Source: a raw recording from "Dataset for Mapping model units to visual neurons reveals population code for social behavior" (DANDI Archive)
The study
Lobula columnar (LC) neurons carry visual signals from the optic lobe to the central brain of Drosophila, where the axons of each type converge in one optic glomerulus. The authors ask how LC types together encode the sight of a female and guide male courtship, using behaviour with silenced LC types, a neural network model and calcium imaging.

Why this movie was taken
It is one of many recordings made to measure visual responses in five types (LC6, LC11, LC12, LC15, LC17), in the right hemisphere of head-fixed males (4-7 days old) on an air-supported ball. A screen on the fly's right showed moving spots and an animated female. The file names neither the LC type nor when each stimulus played. Single-plane two-photon imaging of GCaMP6f (brighter when calcium rises) shows massed axon terminals, not single cells. Left: fluorescence. Right: smoothed rise above each pixel's 25th percentile in this clip. It is a 59.7 s excerpt, 200 frames about 0.3 s apart, each averaging 15 raw frames. Sideways motion was corrected; depth motion and bleaching were not. Speckle is photon noise. Scale not recorded; orientation uncertain. The clip was not chosen for its content and may be uneventful.

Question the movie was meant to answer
Does calcium in these LC axon terminals change during the visual stimulus session, and if so when and where in the glomerulus?

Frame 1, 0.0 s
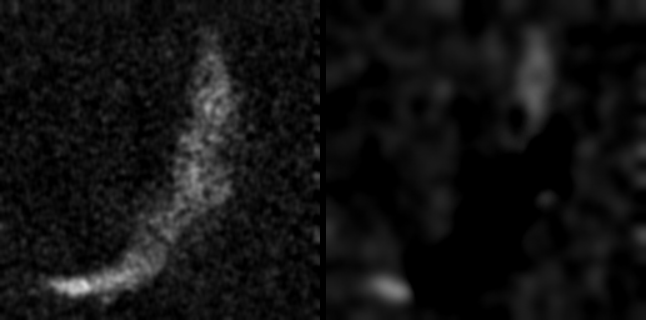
The labelled structure is the massed output of one LC type. Each LC neuron samples a small patch of visual space with dendrites in the lobula, and its axon runs with its siblings into a single optic glomerulus, where the terminals contact central-brain neurons. When moving objects excite these cells, spikes or graded depolarisation should open voltage-gated calcium channels in the terminals. Calcium then triggers transmitter release and brightens GCaMP6f, which lags by tenths of a second and decays more slowly. The experiment asks whether spots or an animated female drive such calcium rises. Because axons from many cells intermingle, the signal reports the population.

At this moment the terminals seem mostly near rest. Resting GCaMP6f outlines a curved neuropil with a broad, mottled arm, probably the glomerulus, that tapers into a thin, brighter end, possibly the bundled axons entering it. Most of the middle sits at or below its own low reference level, so no population-wide response is under way. Calcium may be slightly raised at the far end of the broad arm and near the thin tip. These weak patches could be the tail of an earlier response, but a small depth shift or early, less bleached signal would look similar.

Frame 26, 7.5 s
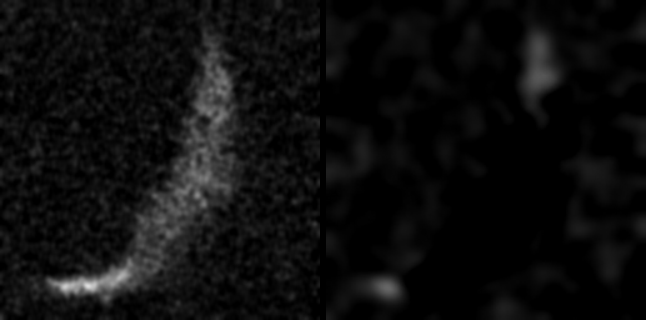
The LC terminals show no clear calcium response over these 7.5 s; the population most likely stays near rest. The weak signals at the far end of the broad arm and near the thin tip do not decay as the tail of an earlier response should. They swing: both ends are strongest at 0.3–0.6 s, fade by 1.2 s, are raised together again at 3.6 s, nearly vanish at 5.1 s and are back now.

The middle of the neuropil swings the other way. It is dimmest at 0.6 s, recovers to about its reference by 1.2–1.5 s as the ends fade, and dims again at 3.6 s and 7.5 s as they return. Calcium entering through the terminals' channels could differ between groups of axons, but this paired rise with a dimmer middle fits better with the brain shifting in depth, probably as the fly moves, so that the plane cuts different parts of a curved glomerulus. The returning signal also makes the earlier suggestions of a response tail or early bleaching unlikely. Small local calcium changes could still be hidden beneath this movement, so the frames cannot show that every axon is silent.

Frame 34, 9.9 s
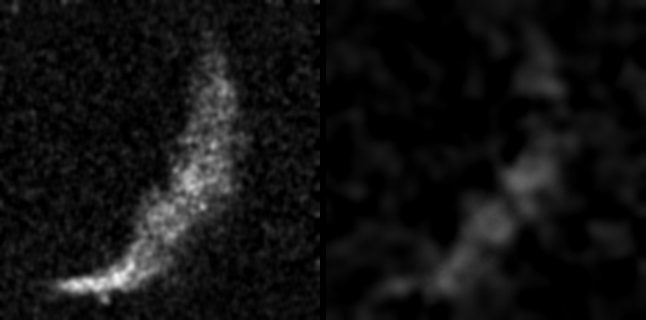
The terminals in the middle of the neuropil brighten as a band for the first time in the clip, but the rise could be either early calcium entry or the end of a movement. The bend and lower arm brighten steadily from their low at 7.5 s, passing their reference only near the end, while the far end and thin tip still look raised at 8.1–8.7 s. By 9.0 s both ends have dimmed sharply. Faint patches then appear in the middle, and by 9.9 s they join into a band along the lower broad arm toward the bend.

This exchange, with the ends losing signal as the middle gains it, fits the brain moving back in depth. The reference is a low percentile, so the middle may simply be returning to its usual resting brightness. A visual response remains possible, but the bend climbs for about 2.4 s, slower than the few tenths of a second in which GCaMP6f should brighten when many LC axons depolarise together, so the drive would have to build gradually. Further brightening across the arm, followed by a smooth decay, would favour calcium; another seesaw with the ends would favour movement.

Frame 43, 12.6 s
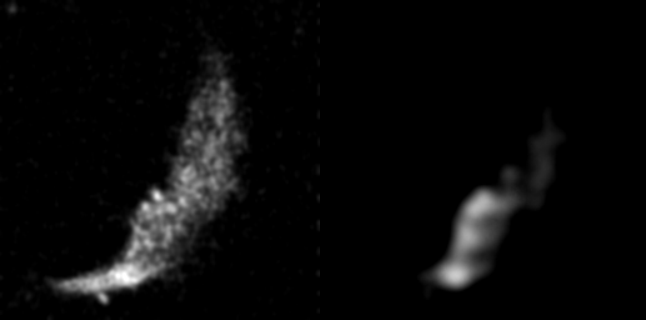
The terminals in the lower arm and bend show their strongest rise so far, but a change in the sampled tissue probably contributes. From 9.9 to 11.7 s the middle holds a weak, flickering plateau, neither growing strongly nor decaying as a brief calcium transient should. That supports a return to the usual plane over early calcium entry. By 12.6 s the rise is clearly stronger and concentrates in the bend and lower arm.

Depolarised axons could produce such a local rise through calcium entry. Yet the lower arm's inner edge has also bulged, with two new bright puncta, and brain movement in depth could bring different axons into view this way, so calcium and movement may both contribute. From 12.0 s the background goes dark across the whole field, probably because stray light from the screen is lost. That light adds to every part of the image, so its loss understates the rise in the bend, hides weak rises elsewhere and makes the far end and thin tip look dimmer than they are. The screen going dark might itself excite or release LC cells, but the frames do not show what it displayed. A smooth decay with a steady outline would favour calcium.

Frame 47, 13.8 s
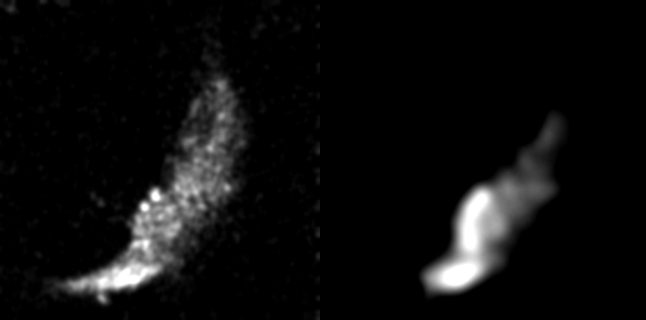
The terminals along the lower arm's inner edge and in the bend now show the largest rise so far, but the plane is probably still shifting through the glomerulus. The bend brightens steadily over about 1.2 s, while the inner edge pauses at 13.5 s before strengthening again and a much weaker increase spreads along the broad arm. Because the field is still dark, the true rise is larger than it looks. One fast burst of calcium entry should brighten GCaMP6f more abruptly and then decay; sustained or successive excitation of different LC axons could produce this slower build-up, and so could a slow tilt.

The anatomy changes too. The bend thickens and the far end narrows, although part of the dimming of the far end and the outermost thin tip is only the lost stray light. Two puncta, possibly large boutons or axons cut in cross-section, stand out on the bulging inner edge, where the rise is strong; they are brightest at 12.9–13.2 s, dim at 13.5 s and return at 13.8 s. The changing outline favours depth movement as a major cause. Calcium may add to it, especially in the weaker spread through the arm, but the frames cannot separate the two.

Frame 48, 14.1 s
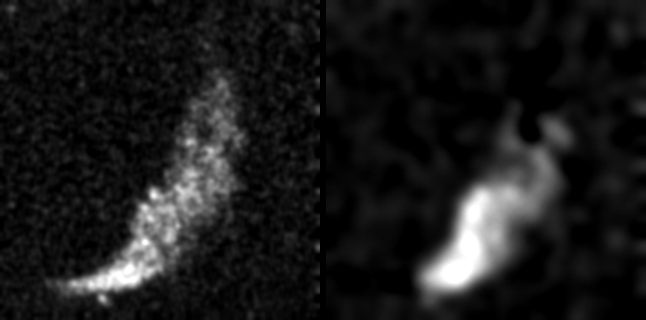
The terminals in the lower arm and bend keep their raised signal, close to its peak for the clip so far. The two strong patches of 13.8 s now appear as one continuous band, but the background light has returned across the field and lifts every part, so the joining is at least partly optical. The rise stays in the same place with the light off or on, so a field-wide change cannot be its source.

The two puncta on the inner edge lose at least about a sixth of their brightness within 0.3 s while the neuropil around them stays raised. GCaMP6f can dim that much in this time as calcium is cleared from a bouton, but small structures slipping out of the plane would do the same. With the stray light back, the far end and thin tip are still roughly a fifth to a quarter dimmer than just before the field went dark, and the bulging edge persists, so the plane has probably not returned to its earlier depth. A sustained calcium rise in the lower terminals remains possible, but no smooth decay has begun to support it.

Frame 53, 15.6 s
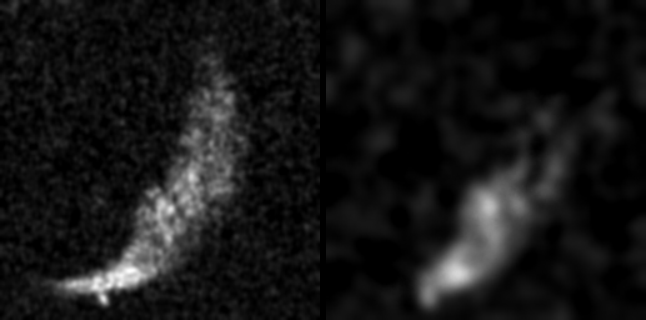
The terminals in the lower arm and bend are losing their raised signal, but they do not follow the simple decay expected after one burst of calcium entry. The inner-edge rise weakens by 14.7 s. A more even rise then extends up the arm at 15.0–15.3 s while the bend stays strong, and the whole band drops clearly within 0.3 s at 15.6 s.

Pumps and exchangers clearing calcium from the boutons could produce the overall fall, and the spread could mean that other LC axons were recruited. The sampled tissue has changed as well: the bulging inner edge flattens by 15.0 s and partly returns at 15.6 s, as the far end of the arm becomes fuller and longer. The small spot beneath the bend now looks joined to it, probably a neurite cut at a different depth. The middle again dims as the far end fills, so depth movement remains a major explanation, with a fading calcium response possible underneath.

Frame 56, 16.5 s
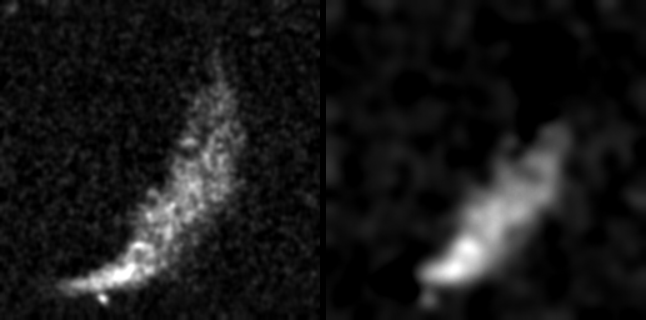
The terminals in the bend brighten again instead of continuing to fade, so the drop at 15.6 s was not the start of a lasting decay. At 15.9 s the rise is weak and even along the bend and lower arm. The bend then strengthens at 16.2 s and again at 16.5 s, as a weaker rise fills in farther up the broad arm.

Renewed excitation of LC axons could do this: GCaMP6f can build over about 0.6 s as calcium enters repeatedly, and a stronger bend would mean its boutons took up more calcium. The inner-edge bulge has flattened, so this rise does not depend on that bulge, which slightly favours calcium. The sampled tissue still changes, however. A small ring-like profile, possibly boutons around a dim centre, appears in the bend, the spot beneath separates again, and the far end thins to a faint strand. Depth movement therefore probably still contributes, and the two causes remain unseparated.

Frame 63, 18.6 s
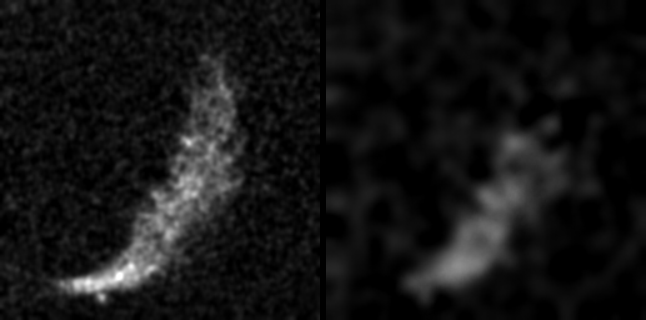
The terminals in the bend and lower arm lose about half of their raised signal over about 2 s, in uneven steps. The bend is still strong at 16.8 s and weakens by 17.1–17.4 s, leaving the middle of the arm about as bright as the bend. Both then hold nearly level until 18.3 s, and much of the remaining fall comes in the last 0.3 s.

If LC axons had been excited, waning input and calcium clearance from their boutons could explain this fall. It is slower and patchier than expected from GCaMP6f after one burst, so activity would have to tail off gradually. The sampled tissue changes a little too: the ring-like profile in the bend is gone by 16.8 s, the thin tip brightens slightly from 17.1 s, the spot beneath the bend dims, and the far end becomes fuller only at 18.6 s. The brain may therefore be drifting back towards its earlier depth. The decline is compatible with a fading calcium response but does not establish one.

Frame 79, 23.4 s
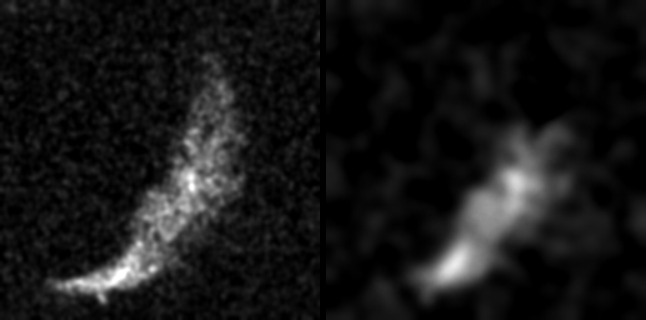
The terminals in the bend and lower arm brighten again without first returning to rest, so the decline by 18.6 s did not end this raised period. The bend and inner edge are strong at 19.5 s, weaken unevenly to a low at 21.9 s, then recover. By 23.4 s two strong patches stand out, in the bend and midway along the arm, joined by a weaker rise.

Repeated excitation of LC axons could produce these swings, with boutons taking up calcium again before clearance is complete. Two patches might mean that different groups of axons are more active, but the stimulus timing is unknown. The lower arm keeps a steadier outline than during the earlier bulging, which leaves more room for calcium. Still, the far end shortens at 19.5 s and is faint at 23.4 s, so depth movement probably contributes. The return towards the earlier depth suggested at 18.6 s was at most partial, because the middle never fell back to its reference.

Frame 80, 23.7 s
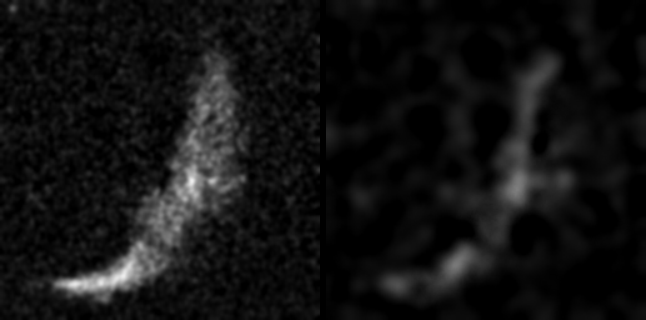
The terminals in the lower arm and bend lose most of their raised signal within 0.3 s, probably because the brain has moved back towards its earlier depth. Between the bend and the middle of the arm, the neuropil falls almost to its reference for the first time since this raised period began. At the same moment the far end becomes fuller and the thin tip brighter, and both show weak rises.

Calcium clearance could dim GCaMP6f considerably in 0.3 s, but it would not brighten the two ends. This is the same seesaw between ends and middle as in the first 10 s, so the swings up to 23.4 s now owe more to depth movement than their steadier outline suggested. Weaker patches remain in the bend and midway along the arm, roughly where the two strong ones stood. They could be residual calcium in more active boutons, or bright structures still partly in the plane.

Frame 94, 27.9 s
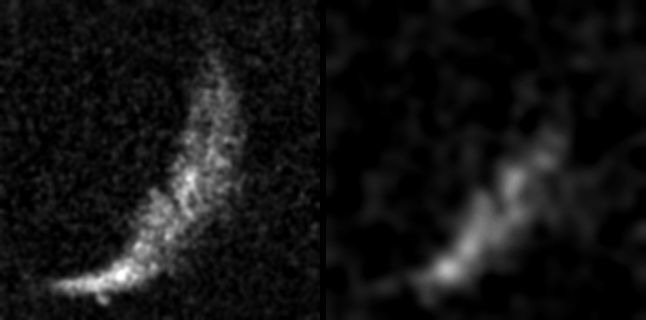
The terminals midway along the arm brighten further instead of decaying, so the patch left at 23.7 s was probably not residual calcium. A punctum there is already bright at 24.0 s, and by 25.2 s it is the strongest of a row running up the inner side of the broad arm, while the thin tip also rises and most of the lower arm sits near its reference. These could be boutons of a few excited LC axons. The upper puncta fade by 25.8 s, however, and the mid-arm one by 26.4 s, while the exchange with the lower arm persists, so a deeper or shallower cut through the glomerulus seems likelier.

The bend and mid-arm brighten briefly and weakly at 25.8–26.1 s, and at 26.4 s nearly all the neuropil is near its reference, which argues against a calcium rise sustained throughout the population. The bend and lower arm then brighten over about 1.5 s, strongly by 27.9 s. Renewed excitation could build GCaMP6f this way, but the inner edge bulges again, the far end thins and the tip loses its rise, so depth movement again probably contributes.

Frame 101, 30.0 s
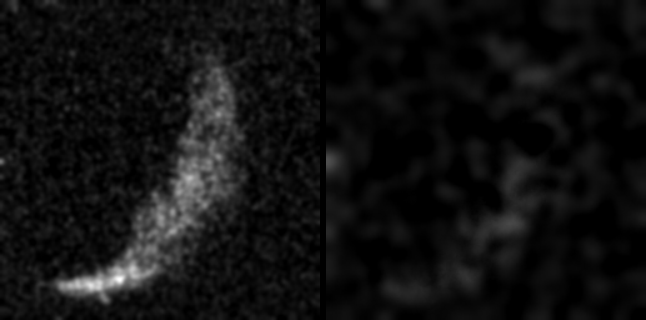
The terminals in the bend and lower arm stay raised for almost 2 s, peak at 29.1 s and then fall back to near reference over about 0.9 s, in two quick steps. The bend weakens at 28.2 s and recovers at 28.5 s. By 28.8 s the rise fills the width of the lower arm more evenly and strengthens at 29.1 s. It drops at 29.4 s, holds at 29.7 s and collapses to faint patches at 30.0 s.

Sustained excitation of many LC axons could produce the broad plateau. The speed of the fall does not rule out calcium: in other flies of this dataset, brief responses of LC terminals lose most of their GCaMP6f signal within about 0.6–0.9 s. The stepped fall is less smooth than those responses, and at the collapse the bend becomes thinner and the far end somewhat fuller, with faint rises there and near the tip. A shift of the plane, as at 23.7 s, is therefore still the likelier cause of the last step, with a modest calcium rise before it possible.

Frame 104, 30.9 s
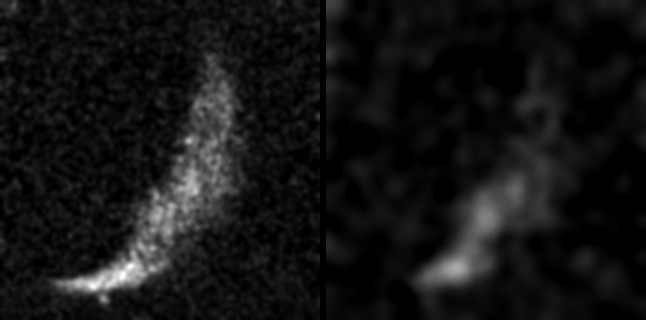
The terminals in the bend and lower arm brighten again within a second of the collapse at 30.0 s, so they had not settled into lasting rest. The rise starts weakly in the bend at 30.3 s, strengthens and spreads up the lower arm at 30.6 s, and by 30.9 s forms a continuous band along the inner side to the middle of the arm. This steadier growth could reflect LC axons being excited again, with calcium entering their boutons faster than pumps remove it.

The ends again change in the opposite direction, however. The thin tip tapers and dims, with a small patch at or below its reference, while the far end narrows and the bend thickens. The spot beneath the bend also separates from it. Depth movement therefore probably contributes again. The recurring place of the rise does not settle the cause: the same axons could be driven repeatedly, or the same tilt of the glomerulus could return.

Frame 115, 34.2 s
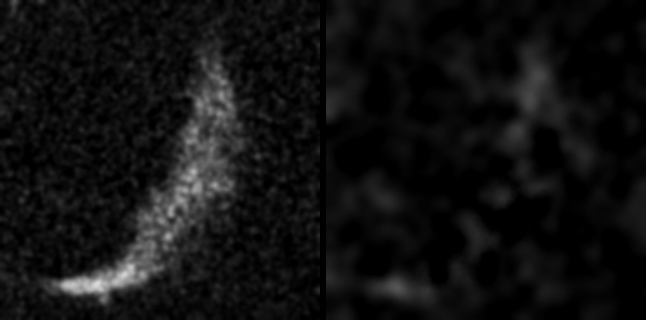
The terminals in the bend and lower arm go through two more rises and then fall back close to their reference, so the growth at 30.9 s was not the start of a sustained response. The rise is much weaker by 31.2–31.5 s, strong in the bend and patchy up the arm at 32.1 s, and weaker again at 32.7–33.0 s. By 33.6 s it forms a continuous band from the bend to midway along the arm, still strong at 33.9 s. Repeated bouts of LC excitation could load the boutons with calcium in this way, and the evenness of the last band leaves some room for a population response.

By 34.2 s, however, the band is almost gone, lost within 0.3 s, while the far end fills out and the thin tip thickens, both with weak rises. That is faster than GCaMP6f usually clears after a response, and clearance would not brighten the ends. The swings, with peaks roughly 1.2–1.5 s apart, therefore probably follow movements of the fly that shift the plane; regularly repeated stimuli cannot be excluded without their timing.

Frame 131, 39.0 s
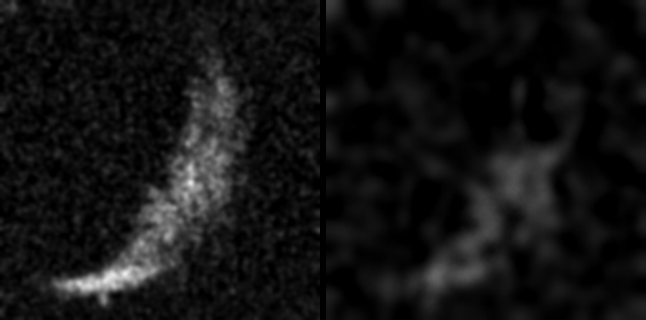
The LC terminals pass through a quiet spell and then brighten again through the lower arm, following the same exchange between ends and middle as in the first 10 s. From 35.1 to 36.6 s the bend and most of the arm sit at or below their reference, while the far end and thin tip show their own rises, strongest at 35.7–36.6 s. This gap interrupts the 1.2–1.5 s rhythm suggested at 34.2 s, so that rhythm no longer looks like a steady stimulus or movement cycle.

By 37.5 s the ends have faded and two patches appear, in the bend and midway along the arm. They largely dissolve by 38.1 s, and by 39.0 s a broader, more even rise reaches from the bend to mid-arm. Calcium entering many LC boutons could spread this way, but the far end is dim and partly below reference again, so the plane has probably shifted once more. A weak population response could be riding on that shift.

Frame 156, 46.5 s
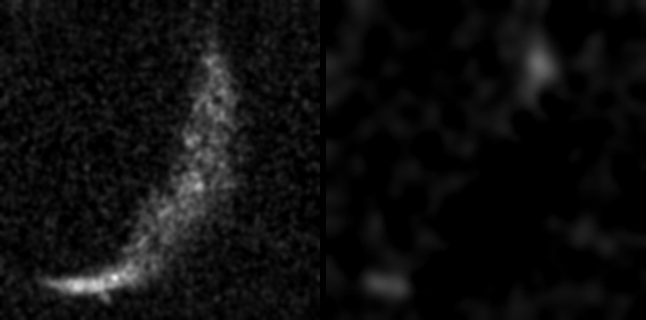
The terminals in the bend and lower arm go through one more slow rise, stay moderately raised until 45.9 s, and then drop abruptly, leaving the middle of the neuropil at or below its reference. The broad rise of 39.0 s thins to a patchy remnant by 41.4 s. It then rebuilds from the bend to mid-arm at 42.6 s, is strongest as a continuous band at 44.1 s, and breaks into weaker patches by 45.3 s that are still clear at 45.9 s. Many LC axons excited over a few seconds could load their boutons with calcium this way. The arm's outline changes only modestly during the build-up, which leaves some room for calcium.

The ending points to movement. Between 45.9 and 46.5 s the bend and lower arm lose about a third of their brightness and narrow, while the thin tip reaches farther out and the far end fills, both with clear local rises. Calcium clearance would not lengthen or brighten the ends, so the plane has probably shifted back to the depth sampled at 35–36 s. Any calcium response at 44.1 s cannot be sized.

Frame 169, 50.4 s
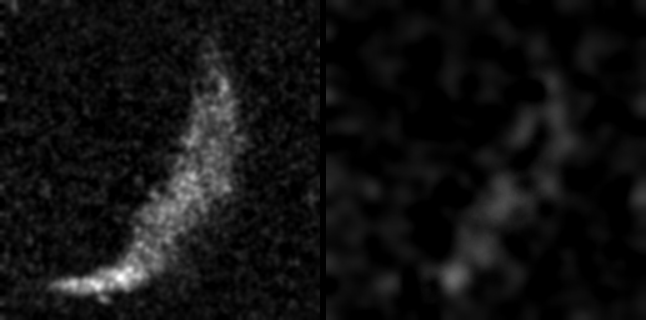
The terminals in the middle of the neuropil stay near or below their reference for about 3 s and then brighten again, so these frames show no sustained calcium rise across the population. The far end and thin tip lose much of their rise by 47.1 s and regain it together by 48.6–49.2 s, while the lower arm becomes thinner and dimmer. Two such distant groups of terminals rising and fading together fits the plane rocking around the depth sampled at 46.5 s better than separate bouts of LC excitation.

By 49.8 s the ends are fading and the lower arm widens. By 50.4 s a weak, patchy rise runs from the bend through mid-arm, strongest in the bend, with two faint strands farther up the broad arm. Calcium entering many boutons could spread this widely within 0.6 s, but the ends fall at the same time, so a depth shift probably dominates. The upper strands might be axons newly in the plane or mildly active; a rise that grows without further change in the ends would favour activity.

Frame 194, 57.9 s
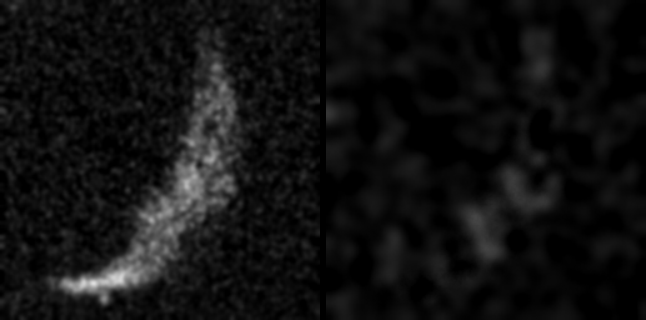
The terminals in the bend and lower arm go through two more weak rises and are again falling toward their reference. The weak rise of 50.4 s did not grow: by 51.6 s it had dissolved while the thin tip and far end brightened slightly, so it fails the test for activity set then. At 54.0 s an even rise fills the width from the bend to mid-arm, but it is nearly gone at 54.3–54.6 s. A second rise builds by 55.2 s, concentrates in the bend at 55.5 s, is patchy but still present at 56.7 s and leaves only faint remnants at 57.9 s.

Many LC axons excited together could load their boutons for the second or two that the later rise lasts, so calcium may contribute. But the brief loss at 54.3–54.6 s comes as the lower arm narrows and the thin tip brightens, and the far end lengthens and brightens again as the later rise fades. Clearance of calcium would not do that, so depth movement probably still dominates, and no visual response can be isolated.

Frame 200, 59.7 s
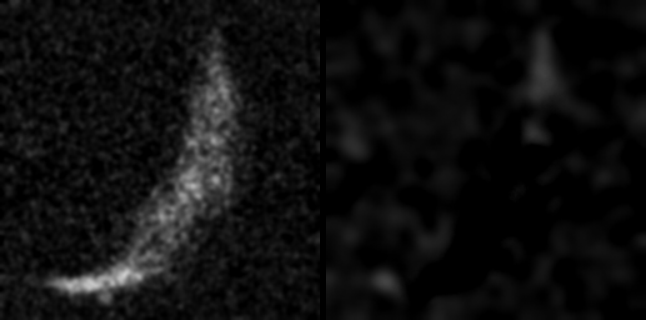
The terminals in the bend and arm finish their fall to reference by 58.2 s, brighten weakly once more, and end the clip with most of the middle again at or below reference. The last rise is patchy at 58.8 s, links bend to mid-arm at 59.1 s, is faint by 59.4 s and is gone at 59.7 s. A brief burst in some LC axons could brighten GCaMP6f this fast, with clearance dimming it over the next 0.6 s.

The ends again argue for movement: the tip is raised at 58.2–58.5 s, loses its rise as the middle brightens, and regains it with the far end at 59.7 s, when the lower arm is thinner and the tip longer. The far end had faded by 58.5 s, before the tip, so the exchange is not perfectly locked; a tilting plane or weak local activity could explain that. Over the whole minute, depth movement probably dominates, and without stimulus times a visual response is neither shown nor excluded.

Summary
LC neurons of one type send their axons into one optic glomerulus, where calcium entering excited terminals drives transmitter release and brightens GCaMP6f. The movie shows these terminals as a curved neuropil with a broad arm, a bend and a thin end, probably the entering axon bundle.

From 0 to 8.7 s the middle swings at or below reference while both ends often look raised. The bend and lower arm then brighten steadily, peak around 13.8–14.1 s and decline unevenly until they drop at 23.7 s. Further rises occur near 27.9–29.7, 30.9–33.9, 39.0, 42.6–45.9, 54.0, 55.2–56.7 and 59.1 s. Quiet spells separate some of them, notably 35.1–36.6 and 46.5–49.2 s.

Throughout the clip the middle brightens as the far end and thin tip dim together, and the reverse, often within 0.3–0.6 s. Rocking of the brain in depth therefore probably dominates, although calcium may contribute. By 59.7 s the neuropil again resembles its state at 0.0 s, less extremely.

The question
The movie answers this only partly. GCaMP6f signal clearly changes, mainly in the bend and lower arm: compare 0.0, 34.2 and 59.7 s, when the middle is near or below reference, with 14.1 s, when a strong band fills it. Whether calcium changes is not established. At 23.7, 34.2 and 46.5 s the band collapses as the ends refill, which clearance would not cause. Other flies in this dataset show what a clear response can look like: terminals brighten by half or more and return to rest within about 1.5 s, without the ends moving oppositely. Nothing here has that form.

The rise at 14.1–15 s leaves the most room for a response, because the bend is brighter than the ends' dimming would predict from the rest of the clip. It follows the only visible sign of the stimulus: stray light fluctuates until 11.7 s, vanishes from about 12.0 to 13.8 s and is steady afterwards, probably as the screen changes. But the rise began around 8 s, before the dark gap, so the gap cannot have started it. Without stimulus times or a calcium-independent marker, no rise can be assigned to a stimulus, and a response is not excluded.

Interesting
First, the strongest rises recur in the bend and lower arm. The boutons there might belong to axons that are driven more strongly, or this part might change most when the plane shifts. At least the LC6 glomerulus has no obvious retinotopy (PMC7744102), so a fixed hot spot need not mark a place in visual space. I favour the shift, with moderate confidence. Volumetric imaging with a co-expressed red fluorescent protein would separate them.

Second, bright puncta appear on the inner edge, as a flickering pair from 12.6 to 14.1 s and as a row at 25.2 s, whose mid-arm member lasts from 24.0 to about 26.1 s. They could be boutons of a few active axons, but more likely are structures crossing the plane; confidence in activity is low. Sparse labelling of single LC neurons, imaged in volume, would test this.

Third, the exchange between ends and middle comes in irregular bouts. It may track walking or other body movements, which might also modulate LC terminals. In behaving mice, depth shifts of a few micrometres change the brightness of synapses (PMC7318612); a link to movement here is plausible but unseen. Aligning the exchange with ball rotation, then measuring motion-corrected calcium in darkness, would test both ideas.

